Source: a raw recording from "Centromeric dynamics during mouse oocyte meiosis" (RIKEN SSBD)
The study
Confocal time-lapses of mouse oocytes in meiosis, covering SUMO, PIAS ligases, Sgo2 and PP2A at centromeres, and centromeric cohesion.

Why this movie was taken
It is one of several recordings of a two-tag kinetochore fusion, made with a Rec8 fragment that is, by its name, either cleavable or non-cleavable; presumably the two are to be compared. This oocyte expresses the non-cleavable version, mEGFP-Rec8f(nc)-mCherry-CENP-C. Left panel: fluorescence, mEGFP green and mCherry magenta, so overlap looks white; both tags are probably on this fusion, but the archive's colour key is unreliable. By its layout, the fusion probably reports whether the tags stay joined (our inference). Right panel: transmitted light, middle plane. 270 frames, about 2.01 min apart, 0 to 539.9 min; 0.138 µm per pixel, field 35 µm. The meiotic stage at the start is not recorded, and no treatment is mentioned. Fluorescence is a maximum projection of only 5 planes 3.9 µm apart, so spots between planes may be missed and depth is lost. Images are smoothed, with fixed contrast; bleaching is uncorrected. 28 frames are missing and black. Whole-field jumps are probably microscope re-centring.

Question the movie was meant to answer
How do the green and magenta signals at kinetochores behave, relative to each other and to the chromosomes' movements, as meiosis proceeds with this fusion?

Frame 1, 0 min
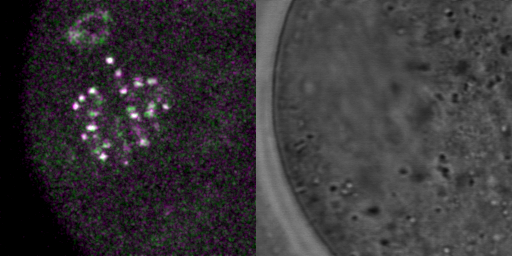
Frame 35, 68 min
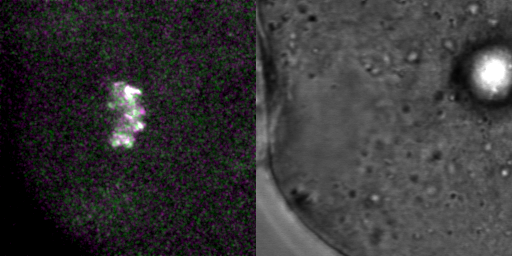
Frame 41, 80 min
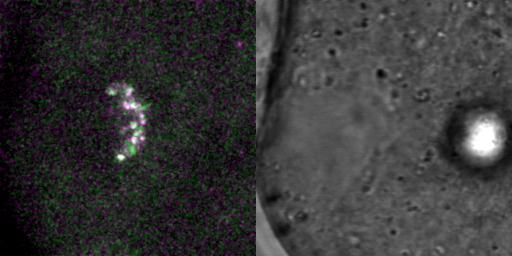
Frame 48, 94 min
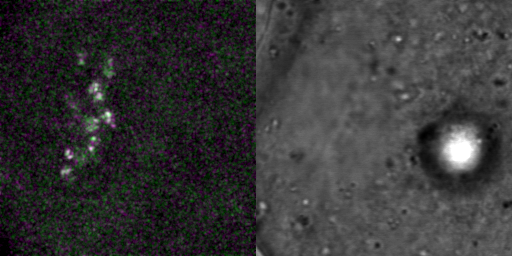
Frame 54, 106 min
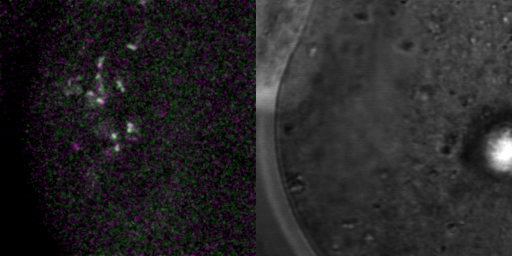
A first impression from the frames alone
Weak fusion signal forms a hollow ring at probable spindle poles in both meiotic divisions. Frames: at 0 min a hollow outline about 6 µm across lies about 12 µm from the kinetochore group, and one chromosome set moves toward it at anaphase I. In metaphase II the patch again looks hollow at several times (about 369, 399 and 415 min, by eye about 4-5 µm across), about 11-14 µm from the plate. Established: acentriolar microtubule-organising material in mouse oocytes can form rings or C shapes at the poles, and the spindle here has no centrosomes. Inference: a CENP-C or Rec8-fragment fusion may bind, or be trapped in, ring-shaped pole material. A kinetochore reporter with a hollow pole pool is not explained by the background. Such a pool could also feed kinetochores with intact fusion after cleavage.

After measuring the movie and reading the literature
Kinetochore reporter also faintly marks egg spindle poles
In four of six mouse eggs examined, a fluorescent reporter built to sit where chromosomes attach to the spindle also faintly labelled probable spindle ends in the first division, seen as a clear hollow ring in only one egg.

What could not be tested comes first. There is no pole or tubulin marker, no uninjected egg and no free-tag control, so neither the identity of the structure nor binding by the fusion is shown. The claimed metaphase II ring did not pass its test: hollowness in the best average was within the range found at random places.

What is seen is this. The oocyte starts just before anaphase I. A hollow outline, about 5 um across in both colours, lies 12-15 um from the kinetochore group, and one chromosome set moves toward it. It is present in 4 of 4 early non-black frames and exceeds random patches by 8 to 18 standard deviations; an unguided ring filter found it in 3 of 4. It appears in single frames, so averaging did not make it, but a maximum projection of five sparse planes could flatten pieces from different depths, so a three-dimensional ring is not proved.

In metaphase II, averages aligned on the kinetochores show two faint patches. In 7 of 8 blocks they are 176-184 degrees apart, 12-15 um out, and they turn together. That geometry is what spindle poles would give. The search sides were chosen after looking, and one single-frame patch was weaker than a random one.

Three of five other movies show pole-side signal in meiosis I: a bar in one cleavable and one non-cleavable oocyte, and weaker patches on both sides of another non-cleavable one. A bar could be an edge-on ring, by inference. L12 failed the measurement and 160210 L1 showed nothing by eye. So the count is 4 of 6 oocytes for pole-side signal, 1 of 6 for a face-on ring.

Colour does not decide. In metaphase II the patch ratio is nearer kinetochores than cytoplasm, but the meiosis I ring is greener than both, and other movies scatter widely. Intact fusion at the pole is therefore unproved.

Mouse oocyte poles carry rings of gamma-tubulin and mDia2, and CENP-V-GFP, a centromere-region protein, is known at oocyte MTOCs and poles. The simplest account is a minor reporter pool on this pole material. Autofluorescence and non-specific trapping remain open, and refilling of kinetochores was not tested. What is left as new is the CENP-C/Rec8-fragment reporter as another example; no passage read reports it, and the probable source paper could not be read. It is a modest finding, mainly a caution for reading this sensor.

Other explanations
1. Autofluorescence or general two-colour property of pole material: about 0.2. For: no uninjected control; both colours would appear; colour ratio is not discriminating. Against: absent or weak in 2 of 6 oocytes, which is weak evidence because focus and spindle orientation differ. Not excluded.
2. Tag-driven or overexpression trapping without CENP-C or Rec8 specificity: about 0.25. For: probably overexpressed reporter. Against: no similar aggregates noticed in the same fields (by eye). Not excluded.
3. Membrane, ER or organelle shell at the spindle end: about 0.1. For: brighter cytoplasm surrounds the spindle zone in several movies. Against: crisp rim about 1.7-2.3 times local background (frames 4-6), inside that shell.
4. Stray kinetochores forming a ring: below 0.05. Stray kinetochores do lie beside the ring in frames 1-7. Against: continuous dimmer rim.
5. Noise or processing. The meiosis I ring is in unaveraged frames and both colours, so averaging did not make it; a maximum projection of 5 planes 3.9 um apart could flatten pieces at different depths into one outline, so a 3D ring is not proved. The meiosis II ring look could come from averaging a moving patch. Paired patches as pure noise: below 0.05.
Feeding of kinetochores after cleavage: untested.

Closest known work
Nearest: PMC8586017 (opened, passages): CENP-V-GFP, a centromere-region protein, at oocyte MTOCs at GVBD and enriched at poles in MI and MII. Same dual location; different protein, no ring in the passages read.
PMC3777981 (opened, passages): gamma-tubulin rings at each end of the mouse oocyte spindle, mDia2 rings overlapping. Same shape and place; different protein.
What is left as new: pole-side signal of a CENP-C/Rec8-fragment reporter, in 4 of 6 oocytes, not found in the passages read.
PMC4319955 (opened, passages): EGFP-PLK1 at poles and kinetochores; CENP-C fusions used as kinetochore markers, no CENP-C pole pool mentioned. PLK1 leaves poles at anaphase I.
PMC12436617 (opened, passages): chromosome-targeted separase sensor in oocytes; no pole pool in passages.
PMC8629431 (opened, passages): CENP-C DNA-binding sequence fused to TEV protease; no pole pool in passages; notes PLK1 recruitment via Meikin-CENP-C.
PMC12214816 (opened, passages): nothing relevant found.
PMC4501430 (not opened): MTOC fragmentation and merging into poles.

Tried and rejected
First two-sided patch search in MII: the 'down' hits were cortical cytoplasm (about 9.5-10.9 um, greener), and the 'up' hit in block 146-157 was also off the pole; redone in a check. The whole-field ring filter often picked other places in MII blocks, so it is not evidence for MII rings; late hits near kinetochores look like edge effects. Registered averages blur in movies with rotating chromosomes. L12 bars tested and not accepted. Pole/kinetochore ratios in a check are biased upward (brightest pixels chosen, display saturated), so not used. No claim about cleavage at the pole from colour.

